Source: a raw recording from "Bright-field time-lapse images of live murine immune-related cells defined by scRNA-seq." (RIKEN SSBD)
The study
The depositors filmed single live mouse cells in bright field, then isolated each with an automated cell picker and assigned its type by single-cell RNA sequencing. One set covers three cell lines (T cell, leukemia, hematopoietic progenitor), apparently imaged as a mixture (inferred from the file name); the other covers primary blood CD4+ T, CD8+ T and B cells. The collection pairs live appearance with a sequencing-defined cell type.

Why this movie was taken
It is one recording of many, of a cell assigned to the T cell line. No treatment, stimulus or control is recorded; medium, temperature and substrate are unknown. Greyscale transmitted light, 20x objective, one focal plane; there is no reporter, and brightness is optical contrast that depends on focus. 30 frames, 1 min apart, 0 to 29 min. The field is a 32 x 32 µm crop, enlarged 4x to 0.08 µm per pixel with one fixed contrast, so fine detail is limited. The crop appears re-centred on the cell in each frame (inferred), so travel across the dish cannot be read. No frames were dropped or averaged.

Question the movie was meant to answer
What do the outline, size and internal texture of this cell look like over 29 min, and do they change?

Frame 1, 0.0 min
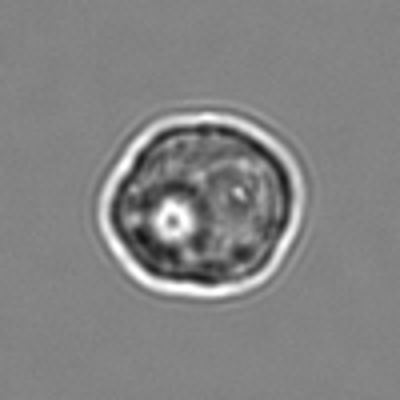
This is a single living cell of a mouse T cell line. Such a lymphocyte has a thin, contractile actomyosin cortex under its membrane, a large nucleus, and a modest cytoplasm holding mitochondria, lysosomes and vesicles. In other work, T cells remodel the cortex within minutes to ruffle, bleb or polarise, while organelles move along microtubules. With no stimulus recorded, the movie asks whether the cell's outline, size and texture hold steady or drift over 29 min.

At the start the cell is rounded and unpolarised, with no leading edge, tail or bleb. It is about 16 by 14.5 µm, much larger than a resting blood T cell (about 6–8 µm in other work), as expected for a growing line. Its continuous, sharp border suggests an intact membrane, and shallow dents and flattened stretches hint at uneven cortical tension.

A finely textured, rounded region in one half, partly bounded by a faint arc, is probably the nucleus; the small bright spot within it could be a nucleolus or an overlying granule. Opposite it lies a compact body about 3.5 µm wide, strongly refracting with a dark centre. I would guess a vacuole or large endolysosome, though a lipid-rich inclusion is possible, and focus shapes its ringed look. Smaller dark and bright granules around it probably mark crowded organelles. Nothing here indicates division or death.

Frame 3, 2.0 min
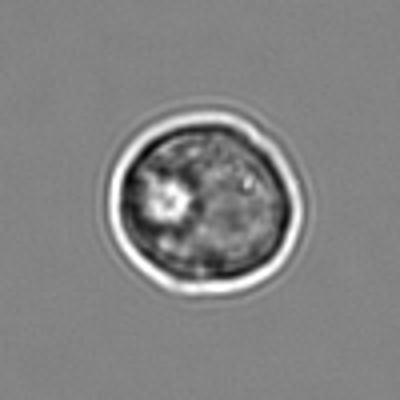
The T cell is actively remodelling its cortex while staying unpolarised. By 1 min the dents of the opening frame had given way to a low bulge flanked by two shallow concavities; by 2 min the cell was rounder, with one clear notch left on the nuclear side. Dents that form and relax within a minute probably reflect local shifts in actomyosin tension, since no bleb or protrusion appears. Projected area fell by about 7% over the two minutes; rounding in depth, tilt or focus could account for that without volume loss.

Inside, the small bright granule moved about 2 µm outward to the rim of the presumed nucleus, then partly back. That motion makes a cytoplasmic granule over the nucleus likelier than the nucleolus I offered earlier. The granule first separated from the large refractile body, so organelles moved independently. In the second minute both, and the notch, shifted the same way around the cell, but the body swung about 30° and the granule only about 13°, so some whole-cell turning is possible but cannot be the only motion. The refractile body looks broader and less regular, but tilting or defocus could explain that.

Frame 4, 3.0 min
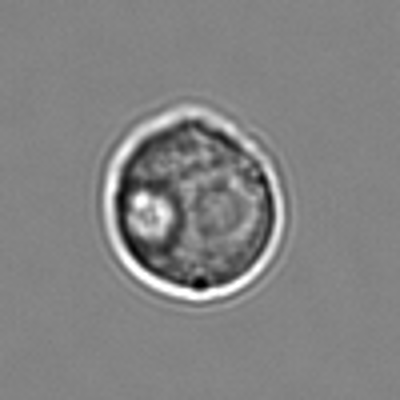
The T cell has turned its mild cortical unevenness into a brief, weak asymmetry. It narrowed by about 1 µm across the axis joining the refractile body and the nucleus and lengthened by a similar amount at right angles, pushing up a low, blunt peak with flattened shoulders. Overall size barely changed, so cortical tension probably redistributed without obvious swelling or shrinkage. This could be the start of a protrusion, but one frame cannot separate that from another passing ruffle or a turn of the cell.

The refractile body moved closer to the plasma membrane and looks rounder, with a sharp bright spot on its flank, perhaps an adjoining vesicle or part of its own rim. A dense dark spot about 1 µm wide now lies against the cortex opposite the peak, probably a granule that moved there or came into focus. The earlier bright granule can no longer be followed with confidence. A smooth disc about 4–5 µm wide is clearer within the presumed nuclear region, so the extent of the nucleus remains uncertain.

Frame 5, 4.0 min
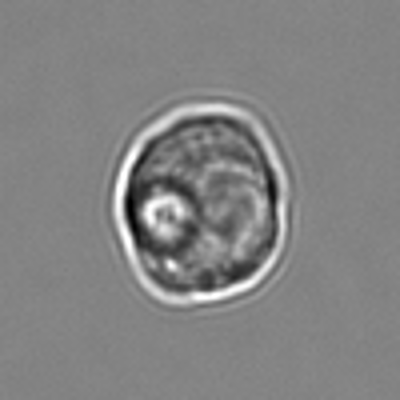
The T cell keeps its slight elongation but does not build a protrusion. The blunt peak has spread into a broad dome, which favours a passing cortical deformation over an emerging leading edge. The cell is now a faceted ovoid, about 16 by 13.5 µm, with a shallow dent beside the nucleus and a flattened stretch beyond the refractile body. Similar overall size suggests that cortical actomyosin is redistributing tension, though some turning of the cell could contribute.

The refractile body keeps its place near the cortex and again shows a clear ring around a dark centre. The sharp bright spot has left its flank, which makes a separate granule likelier than part of the rim. A smaller bright granule now lies about 3–4 µm from the body's centre, near the former dark spot, but I cannot tell whether it is the same one. That dark spot has blurred, probably by leaving focus. Curved bands now replace the smooth disc, so the nuclear boundary stays unresolved.

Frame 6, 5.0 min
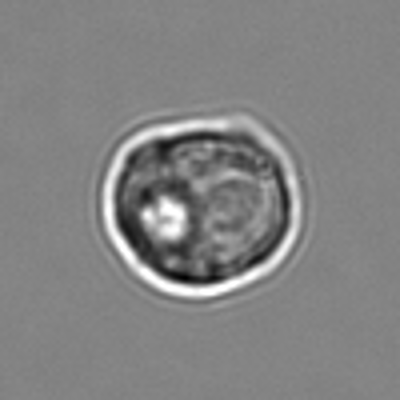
The T cell has reversed its elongation. It shortened by nearly 2 µm along the former long axis and widened by a similar amount along the axis joining the refractile body and nucleus, so it is now about 15.5 by 14.5 µm. These two structures kept their relative positions, so in-plane turning cannot explain the swap, although tilting could contribute. With projected area almost unchanged, cortical actomyosin probably relaxed at the flanks while tightening elsewhere. The dent beside the nucleus has filled out, and the broad dome has flattened. A small, blunt corner with a fainter edge now sits on the nuclear side, perhaps a thin ruffle or membrane lying out of focus.

The refractile body now sits farther from the nearby cortex, mainly because the cell edge moved outward. Its ring has given way to bright lobes, which could mean clustered vesicles rather than one vacuole, but a focus shift could do the same. The bright granule has faded. A smooth arc again bounds a rounded region about 5–6 µm across, supporting a nucleus there.

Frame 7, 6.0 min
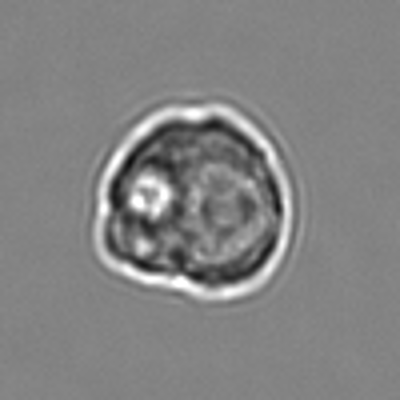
The T cell has pinched its cortex at two places beside the organelle-rich cytoplasm, leaving a broad lobe about 8 µm across between the two notches. This is the strongest local deformation so far. The cell probably tightened actomyosin at the notches while the surface between them yielded. Projected area grew by about 6–7%, which flattening, tilt or focus could produce as well as swelling. The lobe holds granules and has a sharp border, which argues against a fresh, organelle-free bleb. It could be an early protrusion, but notches have relaxed within a minute before. A shallow dent on another side and a slight kink where the blunt corner had been suggest wider cortical unevenness.

The refractile body, the likely same small granule and a dark spot near the cortex all shifted the same way around the cell by roughly 25–30°, favouring whole-cell turning alongside the shape change. The refractile body again shows a ring around a darker centre, so its lobed look was at least partly focus or tilt. The presumed nucleus stays opposite, its boundary still unresolved.

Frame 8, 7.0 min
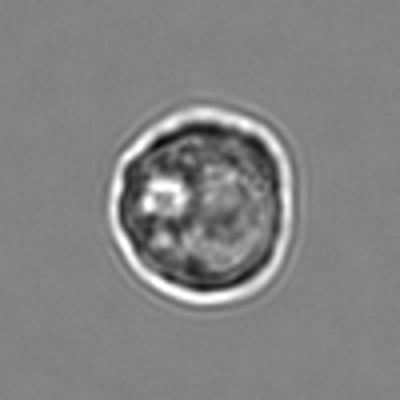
The T cell has relaxed both notches and drawn in the lobe between them, so this was another passing cortical deformation and not an early protrusion. The lobe's border is now a smooth curve, and the dent on the far flank has filled out, probably because local actomyosin tension evened out. The cell narrowed by about 1 µm along the axis joining the refractile body and nucleus, with little change at right angles, and its projected area fell by about 6%, back to where it was before the lobe formed. A small blunt corner now sits beside the refractile body, so the cortex is still uneven.

Relative to the cell's centre, the refractile body moved inward by about 0.5 µm and the small granule by about 1.2 µm, as if carried with the retracting cytoplasm, while the dark spot moved about 1 µm outward, toward its own cortex. The contents therefore did not slide as one, and the whole-cell turning seen earlier did not clearly continue. The granule also closed on the refractile body by about 0.7 µm. The dark spot outlasted its neighbouring notch, favouring a granule over a membrane fold. The nuclear boundary remains unresolved.

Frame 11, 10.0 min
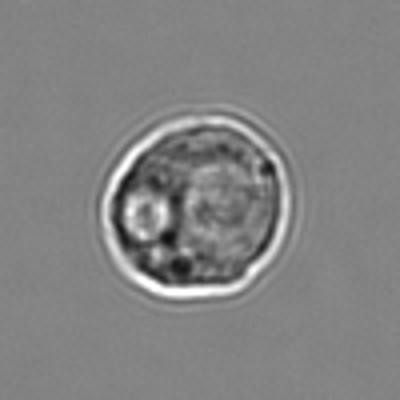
The T cell keeps reshaping its cortex without polarising. At 8 min it pinched a sharp notch beside the organelle-rich cytoplasm, bulging beyond it. By 9 min the notch had smoothed out and the cell had elongated along the axis joining the refractile body and nucleus, then it partly rounded to about 15.5 by 14.5 µm. Projected area fell by only about 6% over the three minutes, consistent with shifting actomyosin tension rather than swelling. A dent on the nuclear flank lasted from 9 to 10 min.

At 9 min a small, faint-edged bump about 2 µm across appeared outside the border near the refractile body and was gone a minute later. It could be a tiny bleb or ruffle; one frame cannot decide.

The refractile body stayed a ring about 3–4 µm wide throughout, favouring one vacuole-like compartment over clustered vesicles. Between 9 and 10 min it swung back about 20° around the cell, moved about 0.8 µm outward to sit close to the cortex, and lost nearly half its brightness, so its appearance probably depends on where it lies in the rounded cell. Dark spots sharpened around it and at the far cortex, where a bright granule had been nearby at 9 min; refocusing of granules could explain this. A smoother rounded region opposite strengthens the case for the nucleus.

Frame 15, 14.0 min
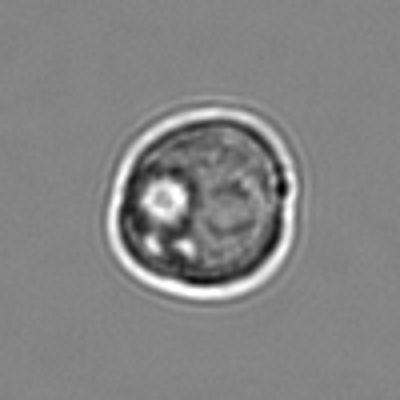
The T cell carried its cortical disturbance from one side to the other, then mostly smoothed out, still without polarising. At 11 min the dent on the nuclear flank had filled out. At 12 min the membrane beside the organelle-rich cytoplasm became ragged and faint-edged over several micrometres, with a notch near the refractile body, perhaps a ruffle or cluster of small blebs. That stretch was smooth by 13 min, while the far cortex was now kinked. By 14 min the cell was nearly round, about 15 µm across, with a small pinch remaining there. Separate local contractions probably explain this as well as a travelling wave.

The dark spot at the far cortex was lost at 12 min, returned at 13 min and now sits in that pinch, so a membrane fold is again as plausible as a granule there. The refractile body lies about 1 µm farther inward; it and two neighbouring granules brightened, probably by refocusing. A rounded region 6–7 µm across at 13 min supports the nucleus, though its boundary has blurred again.

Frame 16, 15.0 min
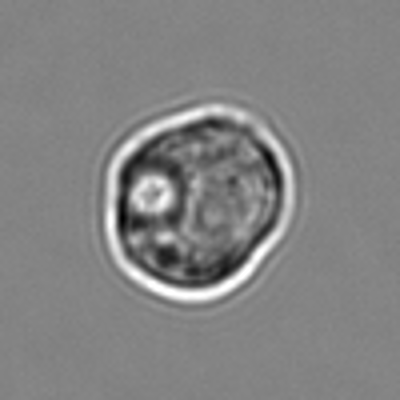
The T cell has released the pinch in its far cortex but tightened elsewhere, changing from nearly round to a faceted, slightly elongated outline without polarising. Its border is now flattened on both sides of a blunt corner near the refractile body, another corner stands on a neighbouring flank, and a shallow dent lies on the nuclear side. The cell now measures about 16 by 14.5 µm, longest obliquely to the axis joining the refractile body and nucleus. Its projected area is unchanged, so cortical actomyosin probably redistributed tension without much volume change.

The dark spot in the pinch vanished as the pinch smoothed out, which strengthens the membrane-fold reading, although a granule leaving focus remains possible.

Relative to the cell's centre, the refractile body moved about 0.5 µm toward the nearby cortex and its two neighbouring granules by about 0.8 and 1.3 µm in a similar direction, suggesting that this cytoplasm moved or tilted together, though not rigidly. Both granules dimmed and a dark spot about 1.5 µm wide appeared beside one, probably through refocusing. Faint curved bands now partly enclose a rounded region about 5–6 µm across, consistent with the presumed nucleus.

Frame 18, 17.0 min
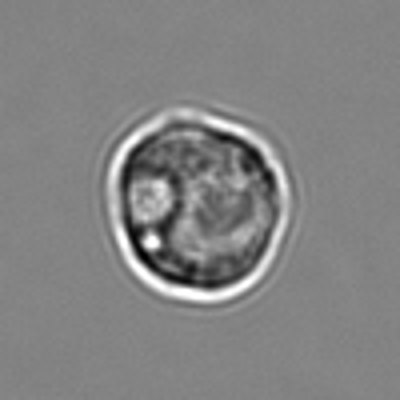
The T cell crumpled one stretch of its cortex and then largely smoothed it, still without polarising. At 16 min the membrane on one flank, between the refractile body and the nuclear side, became scalloped over several micrometres while the opposite side tapered to a blunt corner. By 17 min the corner had rounded and the nuclear-side dent had filled, leaving one low, faint-edged bump on the ragged flank and a slight kink on the far cortex. Like the episode at 12 min, this could be small ruffles or blebs, or membrane folding as actomyosin contracts. At about 15.5 by 14.5 µm, the cell shows no clear sustained size change.

The refractile body stayed against the cortex but changed from a bright ring to a dimmer, mottled disc of similar width, probably by defocus or tilt; the steady width still fits one compartment. One neighbouring granule brightened sharply while the other faded, and the dark spot beside them was lost. A darker patch 4–5 µm wide, partly enclosed by a curved band, may be part of the nucleus.

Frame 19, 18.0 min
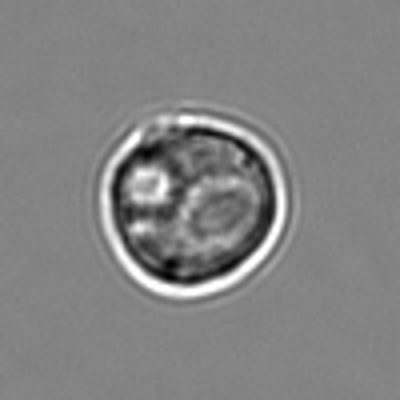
The T cell rounded up to about 15 µm in both directions while its cortex stayed disturbed in one place. The low bump on the ragged flank has gone. Nearer the refractile body, about 3–4 µm of border is now faint and speckled, with a dark patch beneath it. The cortex is probably folding or ruffling there, or forming small blebs. The rest of the border is sharp and the size is steady, which argues against rupture. The kink on the far cortex has smoothed out.

The refractile body, its bright neighbouring granule and a dark spot by the cortex all swung the same way by about 15–20°, suggesting turning of this cytoplasm. The ragged patch lies in the opposite sense from the old bump, so rotation did not carry it there; a new contraction is likelier.

The refractile body is a clear ring again, supporting defocus at 17 min. A pale rim now fully encloses an oval about 6 µm across, the best nuclear candidate yet. It is only about 0.4 of the cell's width, whereas nuclei of other malignant cell lines span 0.6–0.7 of it [PMC8224973], so it is probably only part of the nucleus, a cross-section away from its middle, or another structure. Its nested inner contour could come from focus.

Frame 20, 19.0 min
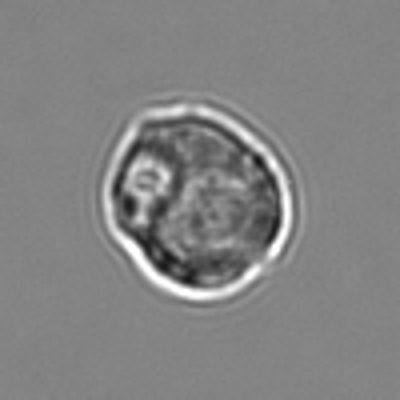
The T cell has smoothed its ragged cortex near the refractile body and deformed elsewhere, again without polarising. That stretch now has a continuous border and a blunt corner, supporting a short-lived fold, ruffle or bleb cluster over membrane damage. A shallow dent has formed on the other side of the refractile body, beside its neighbouring granule, and about 1–1.5 µm of border on the nuclear side has become faint. Local actomyosin contraction probably explains the dent; the faint stretch could be a small ruffle or membrane leaving focus. The cell also lengthened by about 1 µm, obliquely to the axis joining the refractile body and nucleus, going from nearly round to about 16 by 14 µm, while projected area rose only about 5%.

The refractile body and granule now appear joined by a pale bridge, with a dark spot beside it. They may be touching, but blur could join their images, so fusion is not shown. The nuclear candidate's enclosing rim has broken into a mottled region with small dark spots, perhaps chromatin or overlying granules; a focal change could do this without nuclear breakdown.

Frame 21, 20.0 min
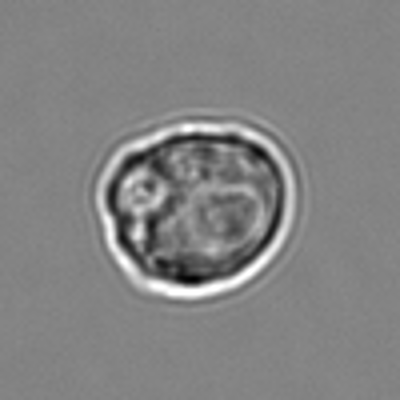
The T cell again swapped its long axis without polarising. It shortened by about 1.5 µm across the axis joining the refractile body and nucleus and lengthened by nearly 1 µm along it, reaching about 16 by 14 µm. Redistributed cortical actomyosin tension probably explains this, although the slightly smaller projected area could also reflect tilt. The faint border on the nuclear side is continuous again, so it was short-lived. The dent beside the neighbouring granule has filled, and a small sharp notch now lies closer to the refractile body. With a flattened shoulder on its other side, the organelle-rich end tapers slightly, but no protrusion has formed.

The refractile body and granule kept a spacing of about 3 µm, and the pale bridge persists but is narrower. They may be attached or simply held in the same cytoplasm; fusion is still not shown. A smooth rim again curves around much of the nuclear candidate, about 6 µm across, which supports a focal change at 19 min over nuclear breakdown.

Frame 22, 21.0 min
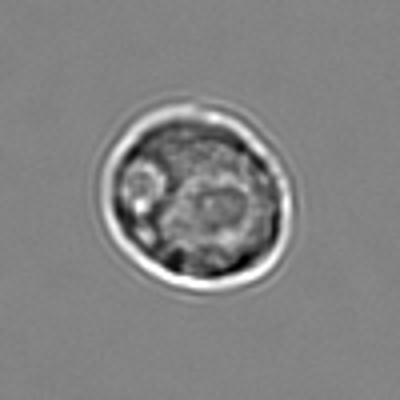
The T cell has relaxed several cortical deformations without rounding up. It stays about 16 by 14 µm, as elongated as a minute ago, but its long axis has swung by roughly 55° and now runs obliquely to the line joining the refractile body and nucleus. The body itself kept its angle about the cell's centre, so in-plane turning cannot explain the swing; redistributed actomyosin tension probably can. The notch beside the refractile body has gone, the flattened shoulder on its other side has bulged out, and the slight taper of the organelle-rich end has not been followed through, so these were short-lived. The nuclear side is now flattened over several micrometres, with a thinner, fainter border, perhaps a new contraction or membrane tilting out of focus.

The refractile body is again a clean ring about 3–4 µm wide. The pale bridge has resolved into a sharp bright spot at its rim and a separate granule about 4 µm from its centre, so two granules blurred together probably made the bridge. One granule moving in while another entered focus is also possible. The nuclear candidate's smooth rim has become a broad, mottled band around a 4 µm oval, probably a focal change, leaving its true extent unsettled.

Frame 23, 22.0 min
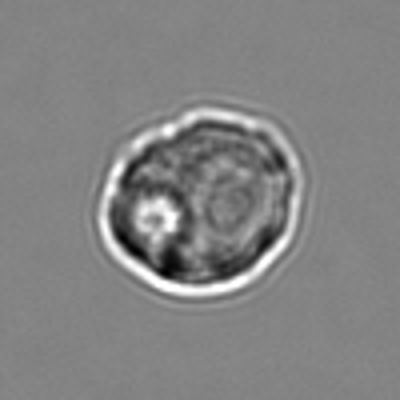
The T cell has crumpled its cortex on one flank while its refractile body moved deeper into the cytoplasm. A sharp notch and several micrometres of beaded, uneven border now lie between the organelle-rich end and the nuclear side, resembling the 12 and 16 min episodes; local actomyosin contraction folding the membrane is the likely cause. The previously flattened nuclear-side stretch has bulged out, and the cell is about 1 µm longer along the axis joining the refractile body and nucleus, without polarising. Projected area rose by about 9%, the largest one-minute change so far, which flattening, tilt or focus could explain without true swelling.

The refractile body swung about 30°, nearly 2.5 µm, around the cell and moved about 0.5 µm toward its centre, while the dark cortical spot shifted less than 1 µm the opposite way and the nuclear candidate barely moved. In-plane turning of the whole cell therefore cannot explain this; cytoplasmic flow, transport or partial rolling could. The body is brighter, with a thicker, lobed ring and smaller dark centre, probably through refocusing. Its two neighbouring granules are no longer separate, leaving only a pale tail, so they may have overlapped it or left focus; fusion is not shown. The oval near 4 µm persists within fainter outer arcs, so the nuclear extent remains unsettled.

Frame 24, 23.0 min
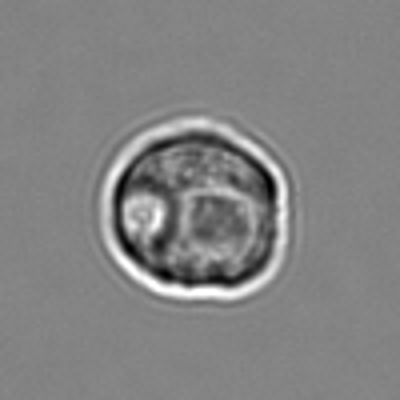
The T cell has smoothed its crumpled flank and drawn in its long axis, rounding to about 15 by 14.7 µm without polarising. The notch and beaded border are gone, so this was another brief fold or ruffle. Its projected area fell by about 7%, undoing most of the rise a minute earlier; such a quick reversal fits tilt, focus or rounding in depth better than volume loss. Its cortex now has a flattened, faint-edged stretch on the nuclear side, ending in a blunt corner, and a shallow dent on an adjoining flank, probably from renewed local contraction.

The refractile body now lies about 1 µm nearer the cortex, so its inward move was reversible. Its rim is smoother and a small bright spot lies in its centre, probably through refocusing. The neighbouring dark spot, if the same one, moved inward, closer to the body.

A pale, angular rim encloses most of a mottled region 5.5–6 µm across, consistent with the nucleus or part of it; the 4 µm oval was probably an inner or focus-dependent contour.

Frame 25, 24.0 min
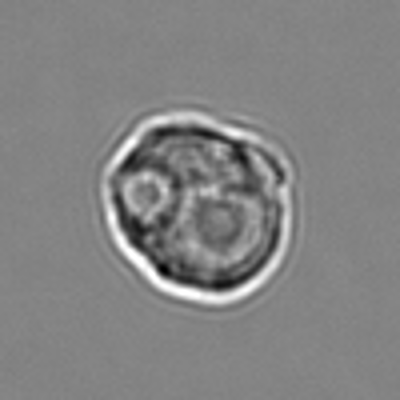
The T cell has opened a pocket beneath the border of one nuclear flank, its clearest bleb candidate so far, near the blunt corner seen a minute ago. The pocket is about 4 µm long and 1.5–2 µm deep, with a thin, faint outer edge, and a dark inner band crosses its base. The outer edge projects only about 0.3 µm beyond the earlier border, whereas the dark band lies about 1 µm deeper than the cortical band did at 23 min. In other cells, blebs form when pressure lifts membrane off the cortex or bulges it through a weak spot, so the band may be cortex that has pulled inward from the membrane. A ruffle or membrane fold overlapping the cell could look similar, and the small outward bulge makes that at least as likely.

The cell also lengthened by nearly 1 µm at right angles to the refractile body–nucleus axis, regaining about 3% of projected area. Its last dent has smoothed, while a sharper corner beside the refractile body suggests renewed uneven tension.

The refractile body slid about 1.3 µm around the cell while the nuclear candidate barely moved, so local cytoplasmic flow or partial rolling is likelier than in-plane turning. The angular nuclear rim has become a broad band around a 4 µm disc, probably through focus.

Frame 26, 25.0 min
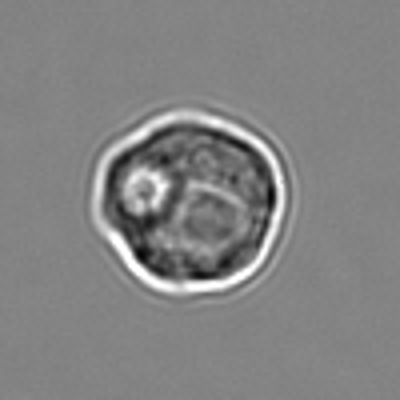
The T cell has lost the pocket on its nuclear flank within a minute, and that border is again a single smooth curve with no dark band across a base. The dark band returned about 1 µm outward to lie under the membrane, but the outer edge stayed within about 0.1 µm of where it was. In other cells, blebs retract over 1–2 min as a rebuilt cortex contracts and draws the membrane inward [PMC4632591]. The speed fits, but no membrane was visibly drawn in, so cortex re-forming beneath a membrane that stayed put, or a ruffle or fold settling flat, is at least as likely as classic bleb retraction.

The cortex has meanwhile yielded around the refractile body, where a blunt lobe about 8 µm wide now sits between two shallow concavities, much as at 6 min. The membrane there lies about 0.6 µm farther from the body, which itself sits nearer the cell's centre. Projected area changed little, so contraction elsewhere probably pushed cytoplasm into this softer stretch; polarisation is not established.

The refractile body's ring is brighter and lobed, with a bright spot on its rim, as at 22 min, when it also lay farther in. An angular rim again encloses about 5.5 µm around the nuclear candidate. Both returns fit focus or tilt better than organelle remodelling.

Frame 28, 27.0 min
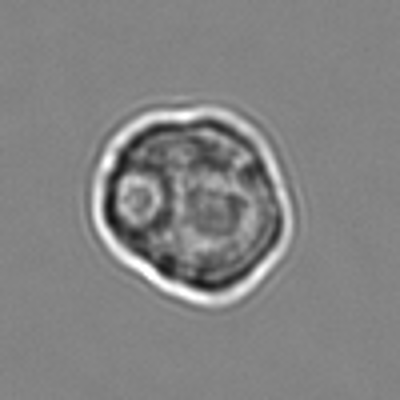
The T cell first smoothed the lobe around its refractile body, then became faceted again, still without polarising. By 26 min both concavities had filled out and the cell was nearly round, so the lobe was another passing deformation, leaving one blunt corner on the flank between the organelle-rich and nuclear ends. That corner persisted and grew more prominent by 27 min, beside a flattened, slightly dented border, while a second corner formed on the nuclear side and a dent opposite. Uneven actomyosin contraction is the likely cause. The cell is now about 16.5 by 15 µm, elongated obliquely, and its projected area rose by about 8% in this last minute; flattening, focus or tilt could account for this without swelling.

The refractile body moved slightly around the cell, then about 1.3 µm back, ending farther from the cell's centre. Small dark spots did not follow its first shift, favouring local flow or rolling over in-plane turning. Its smoother, dimmer ring and the loss of the granule seen beside it at 26 min suggest refocusing. The angular nuclear rim again gave way to a broad band around a 4 µm disc, so nuclear remodelling is not shown.

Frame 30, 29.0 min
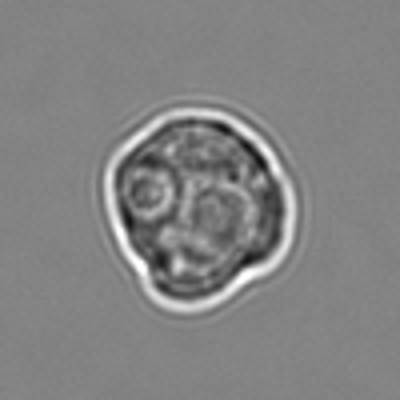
The T cell ends the movie still reshaping its cortex. At 28 min it reached its strongest stretch since 4 min, about 17 by 14.5 µm, with its largest projected area, about 9% above the movie's mean. The shallow dent between its organelle-rich and nuclear ends sharpened while the opposite flank became beaded, probably through actomyosin folding the membrane. By 29 min the cell had shortened again and area had fallen by about 6%. The beading had mostly smoothed, the dent had deepened, and a second concavity had opened toward the nuclear side, leaving a blunt lobe about 8 µm wide. Its sharp border and granules resemble the lobe at 6 min, favouring cytoplasm squeezed between contracted stretches over a fresh bleb. The movie ends before showing whether it retracts or becomes a protrusion.

A dark spot stayed in the deepening dent throughout, consistent with a fold or a granule. The refractile body kept its ring and place near the cortex, and an angular rim again partly encloses the nuclear candidate.

Over 29 min, then, this unpolarised cell changed outline within minutes without sustained swelling, shrinkage, division or visible death. The refractile body came to lie about 1 µm farther from the cell's centre, on average, in the last ten minutes than in the first ten, and looked dimmer the farther out it lay. Movement, tilt and focus therefore explain much of the changing texture.

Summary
This cultured mouse T cell probably balances pressure against a contractile actomyosin cortex, which repeatedly deformed and relaxed without establishing a front or rear. Early dents gave way to slight elongation at 3–4 min, which reversed by 5 min. Paired notches squeezed out a granule-containing lobe at 6 min and relaxed by 7 min. Ragged border appeared at 12, 16, 18, 22 and 28 min and largely cleared within about a minute. The long axis swung between directions several times, as at 20–22 min. At 24 min a pocket opened beneath one border, possibly a bleb or fold; it was gone at 25 min, although the outer edge there had hardly moved. The cell stretched to about 17 by 14.5 µm at 28 min and ended with another lobe between two concavities, its outcome unseen.

A refractile body, probably a vacuole or endolysosome, persisted opposite the presumed nucleus while nearby granules shifted or left focus. It came to lie farther out, from about 3.2 µm off the cell's centre on average in the first ten minutes to about 4.2 µm in the last ten, and dimmed. No division or death was visible.

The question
The movie answers the question partly. The outline clearly changes: it is irregularly round at 0 min, notched at 6 min, nearly smooth at 17 min apart from a low bump, crumpled on one flank at 22 min and lobed at 29 min. Size shows no sustained trend: the cell stays roughly 14–17 µm across and its projected area varies by about 4% (standard deviation), with single-minute changes of up to 9%, although volume cannot be measured from one plane. Texture also changes: the refractile body is a bright ring at 0 and 22 min, mottled at 17 min and a dim ring at 29 min. Its brightness falls closely with its distance from the cell's centre, so position, tilt or focus could explain much of this. The rimmed oval taken for the nucleus, about 6 µm wide, is small for this cell, since nuclei of other malignant lines span 0.6–0.7 of the cell's diameter [PMC8224973]; internal remodelling and the nuclear boundary remain uncertain. One cell cannot establish what is typical of this line, but a second T cell in the set shows a similar area variation with deeper lobes, and a third carries a similar ring-like body.

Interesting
1. The cortex deforms locally and usually recovers within a minute or two. This could reflect intermittent myosin contraction, with occasional blebbing. I am confident of the shape changes, but not of their cause. Imaging every few seconds with actin and membrane reporters, with and without a ROCK or myosin inhibitor, would test it.

2. The refractile body keeps a width of about 3.5–4 µm throughout while its brightness follows its position. This suggests one stable compartment viewed at changing depth, perhaps as the cell rolls, although the dark fringe near the border could add to the dimming. It could be a vacuole, swollen endolysosome or lipid-rich inclusion. I am confident it persists, but not of its identity. LysoTracker, a neutral-lipid dye and fluid-phase dextran, imaged in z-stacks, would help separate these.

3. The refractile body and nuclear candidate stay on roughly opposite sides, with the body swinging by up to about 30° in a minute but staying within about 30° either side of one direction. Cytoskeletal anchoring or crowding by the nucleus could maintain this arrangement; attachment to the dish could limit tumbling. I am moderately confident of the arrangement. A DNA dye with centrosome and microtubule labels, followed by brief nocodazole treatment, would test anchoring, and interference reflection would show attachment.

